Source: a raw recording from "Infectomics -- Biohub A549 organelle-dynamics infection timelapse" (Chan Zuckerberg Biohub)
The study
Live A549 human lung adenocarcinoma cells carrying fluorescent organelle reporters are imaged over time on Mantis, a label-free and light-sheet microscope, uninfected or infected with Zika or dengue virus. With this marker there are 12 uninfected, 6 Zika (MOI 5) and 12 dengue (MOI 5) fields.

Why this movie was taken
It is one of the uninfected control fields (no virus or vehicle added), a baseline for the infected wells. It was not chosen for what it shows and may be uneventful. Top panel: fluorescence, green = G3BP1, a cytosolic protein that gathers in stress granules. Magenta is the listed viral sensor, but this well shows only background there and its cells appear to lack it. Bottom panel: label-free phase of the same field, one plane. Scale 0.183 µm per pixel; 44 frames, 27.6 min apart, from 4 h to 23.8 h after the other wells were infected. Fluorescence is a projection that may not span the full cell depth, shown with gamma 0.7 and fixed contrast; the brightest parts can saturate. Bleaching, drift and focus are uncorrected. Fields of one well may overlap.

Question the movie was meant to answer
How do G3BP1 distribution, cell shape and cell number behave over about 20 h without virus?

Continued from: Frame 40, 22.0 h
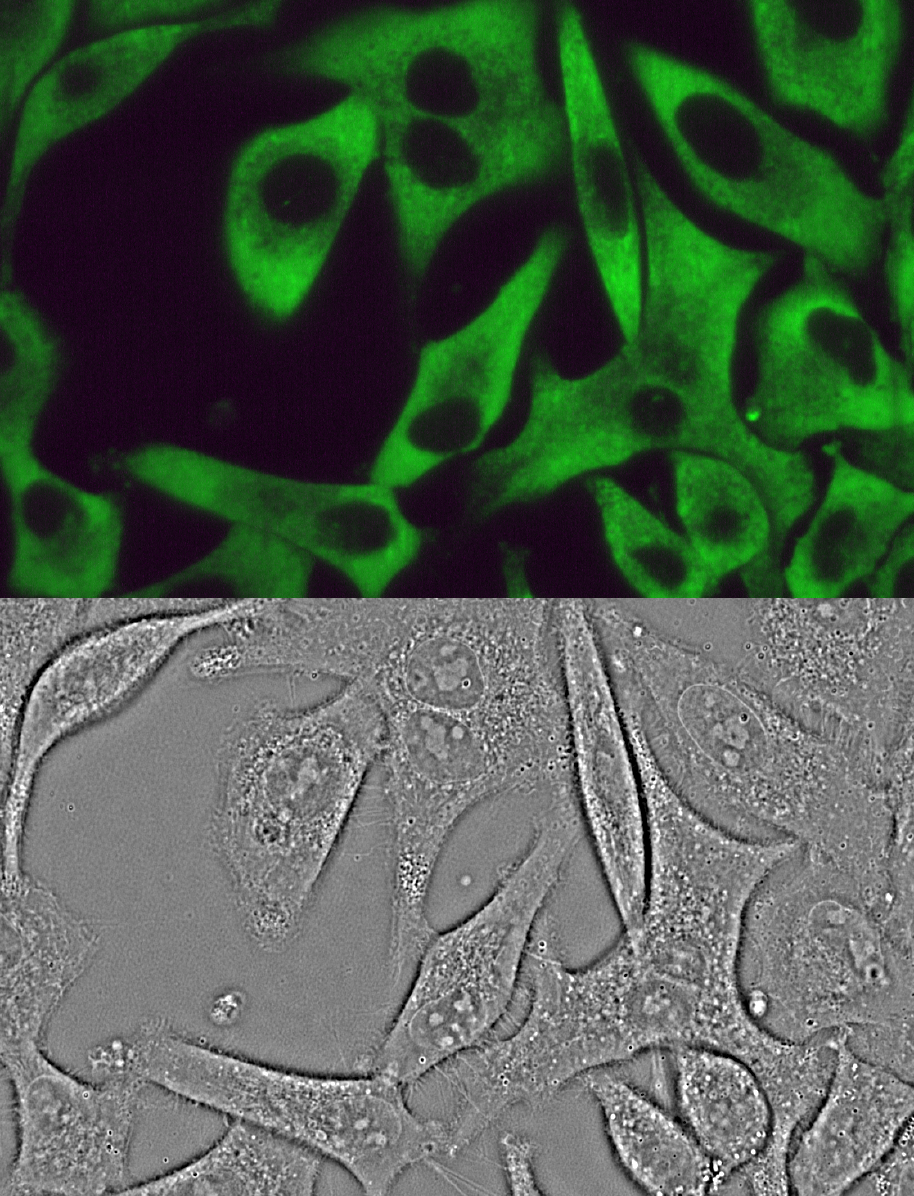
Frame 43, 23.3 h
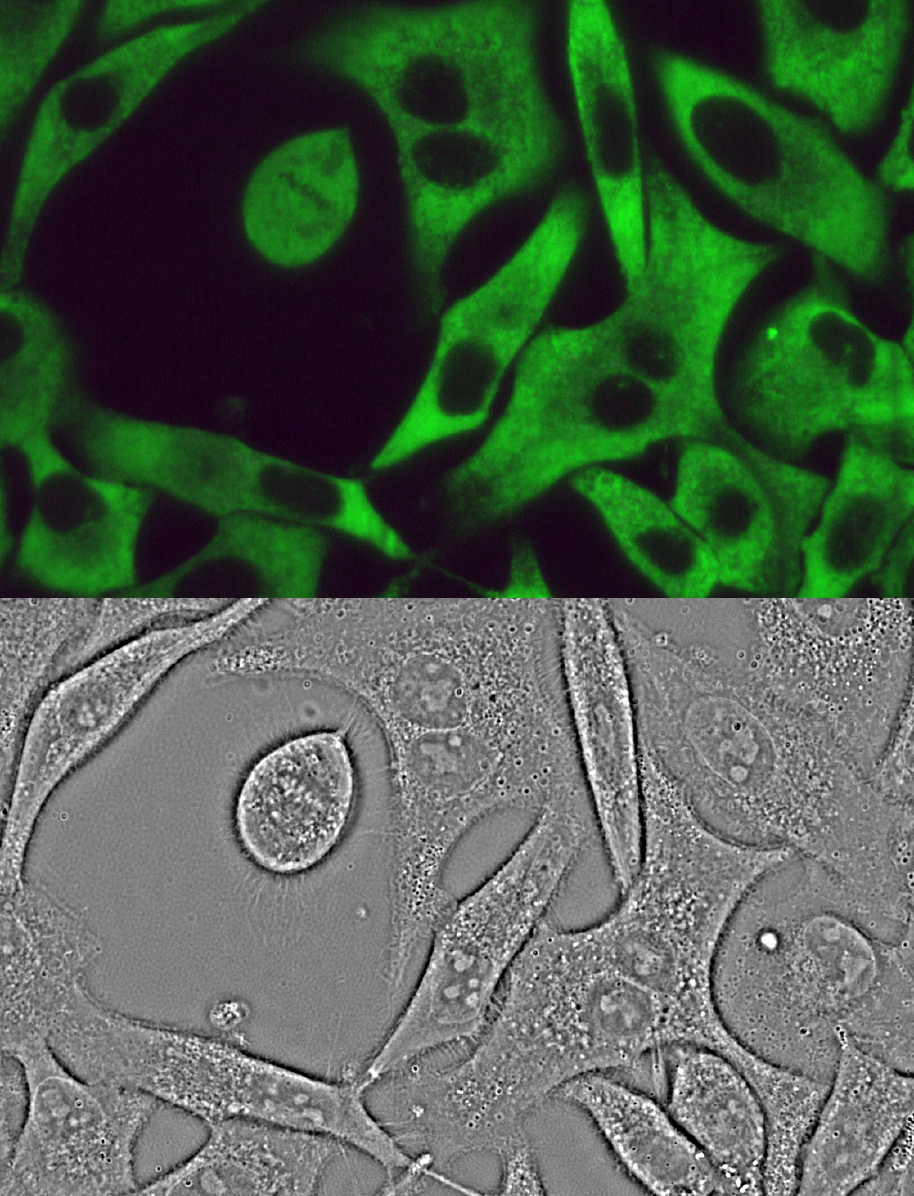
The lone cell, round and poorly attached at the start, enters mitosis, so it has recovered enough to cycle. It keeps a G3BP1-free nucleus until 22.9 h. By 23.3 h it has rounded up, G3BP1 fills the former nuclear space, and a dark bar probably marks the metaphase plate. The bar lies across the long axis, consistent with a spindle along it. Rounding opens a gap beside the sisters, while retraction fibres retain the old footprint.

The central cell's daughters keep polarizing. The lower one spreads against the left-edge cells and draws out an opposite, G3BP1-rich point from 22.4 h, while its nucleus shifts away from that point. The upper daughter's nucleus turns toward its long axis. They still meet at a narrow point over two hours after separating, either an uncut bridge or ordinary contact.

The binucleate cell advances toward the upper daughter. The right-hand bright speck moves with a phase-bright body, favouring a mobile fragment over a stress granule; G3BP1 otherwise stays diffuse.

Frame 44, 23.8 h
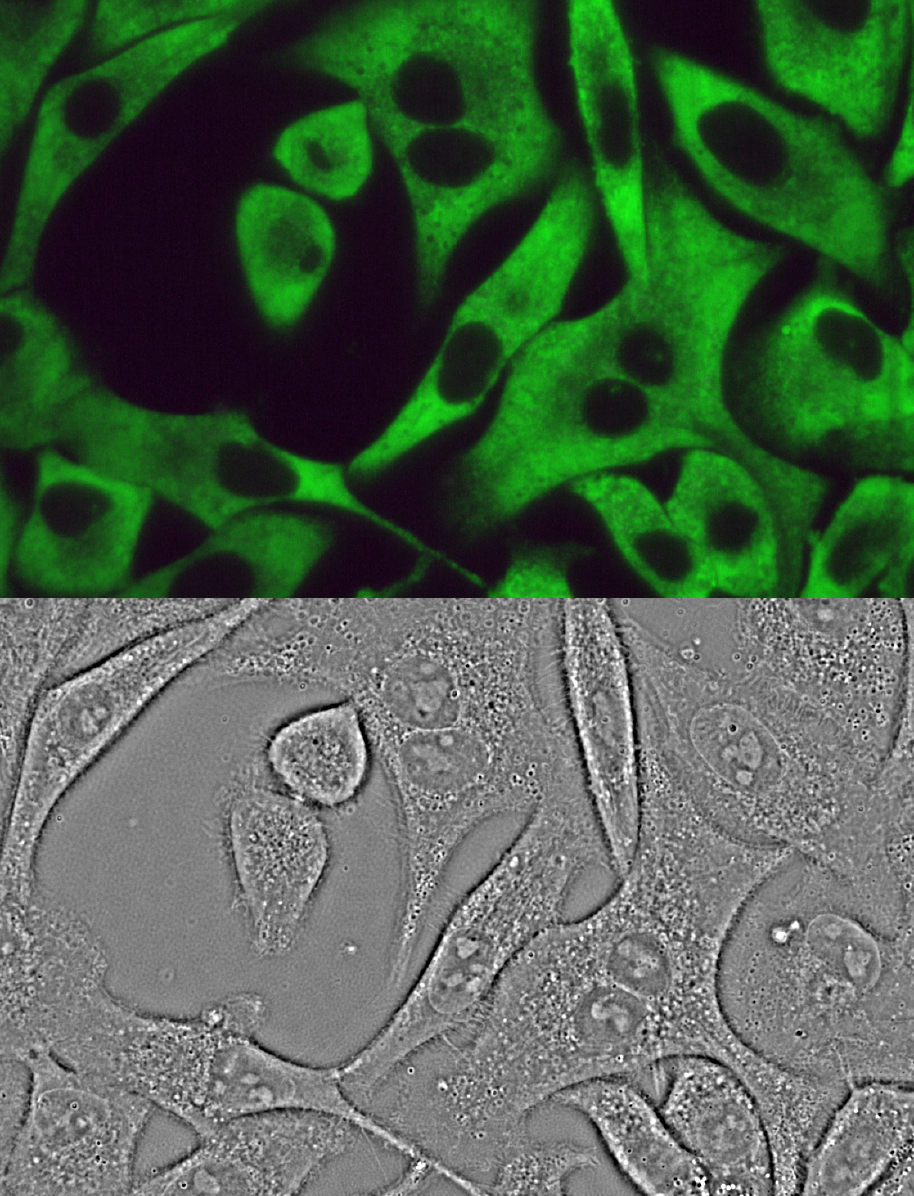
The lone cell completes division, the third clearly seen in this field, so the cell that began round and weakly attached has produced two daughters. They separate across the 23.3 h plate, supporting a spindle along the long axis. Anaphase and furrowing therefore fit within one 28-minute interval. Small G3BP1-poor areas in both daughters are probably re-forming nuclei, although vacuoles could contribute to the dimmer patch in the lower one. That daughter already flattens and tapers along the mother's retraction fibres, while its sister stays compact against the product of the 7.2 h division. In that neighbour two nuclei still abut within apparently continuous G3BP1, with no border reaching the cell edge, so it is probably a second binucleate cell.

The central cell's lower daughter shifts its nucleus toward the left-edge cells and thins its opposite point into a long tail, probably now its rear. It still meets its sister, so abscission remains unresolved.

G3BP1 stays diffuse. Across these 20 h, protrusion, recoil and division reshape these uninfected cells without a clear stress-granule response, while division and migration both change the count.

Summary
These A549 cells crawl by pairing actin-driven protrusion with adhesion release and contraction. G3BP1 stays dispersed in the cytosol and out of interphase nuclei throughout. The central cell repeatedly built and dropped fronts (5.4–16.4 h), often after meeting neighbours. The slender cell recoiled at 17.4 h and regrew its upper end by about 18.7 h. Early rounded cells later spread, the lone one from 5.4 h and the touching pair from 9.1 h.

Mitosis was clear in three cells: the triangular cell (7.2–7.7 h), the central cell (20.6–21.0 h) and the lone cell (23.3–23.8 h). A right-edge cell probably also divided (19.7–20.1 h), and another near the lower right (16.0–16.9 h). G3BP1 entered the former nuclear space when the envelope broke down, was kept out of the condensed chromosomes, and was excluded again as nuclei re-formed.

The triangular cell's daughters probably failed to stay apart. Their bodies merged at about 10 h, and from 10.4 h to the end their nuclei lay together in apparently continuous cytoplasm.

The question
The movie answers this partly. G3BP1 distribution is clearest: it stays diffuse throughout and through divisions, with only small specks or rim-bright spots, and compact bright spots do not increase over the 20 h. The reporter itself can condense, because one Zika and one dengue field of the same set show cells with many discrete bright granules by late times. Their absence here is therefore informative, although granules outside the sampled depth or below resolution could be missed. Shape changes constantly, and several rounded cells become spread or tapered. Cells and cell parts in view rise from roughly 11 at 4.0 h to about 20 at 23.8 h, through both division and entry from the edges, while the G3BP1-bright share of the field grows from about a quarter to a half. That is not a growth rate, especially if the 7.2 h sisters are one cell, and one field cannot represent all uninfected wells.

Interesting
1. The 7.2 h sisters separated, kept a narrow contact until about 9.1 h, then shared apparently continuous G3BP1. Their nuclei stayed some 10–13 µm apart and turned as a pair, and the sharp line between them never reached the cell edge, as expected of abutting nuclear envelopes. I favour late furrow regression giving a second binucleate cell; persistent overlap is less likely but not excluded. A membrane and midbody marker, or photobleaching one half to see whether G3BP1 exchanges, would decide.

2. Dividing cells kept retraction fibres, and daughters respread along them (7.7, 21.0–22.0 and 23.8 h). In other cultured cells such fibres act as a memory of the mother's shape and guide respreading (PMC7614879). I am fairly sure of the alignment here, less of its cause. The spindle did not always follow the old axis: the central cell's plate was oblique, the lone cell's lay straight across. Active integrin imaging, laser-cutting fibres or micropatterned substrates could test the link.

3. The lone cell gained G3BP1-free vacuoles (clear by 11.4–11.8 h), which regrouped and mostly vanished by 19.2 h, about four hours before mitosis. Macropinocytosis followed by lysosomal processing is possible; a link to mitosis is speculative in one cell. Fluorescent dextran, a lysosome marker and macropinocytosis or PIKfyve inhibitors, followed across many divisions, would test both ideas.

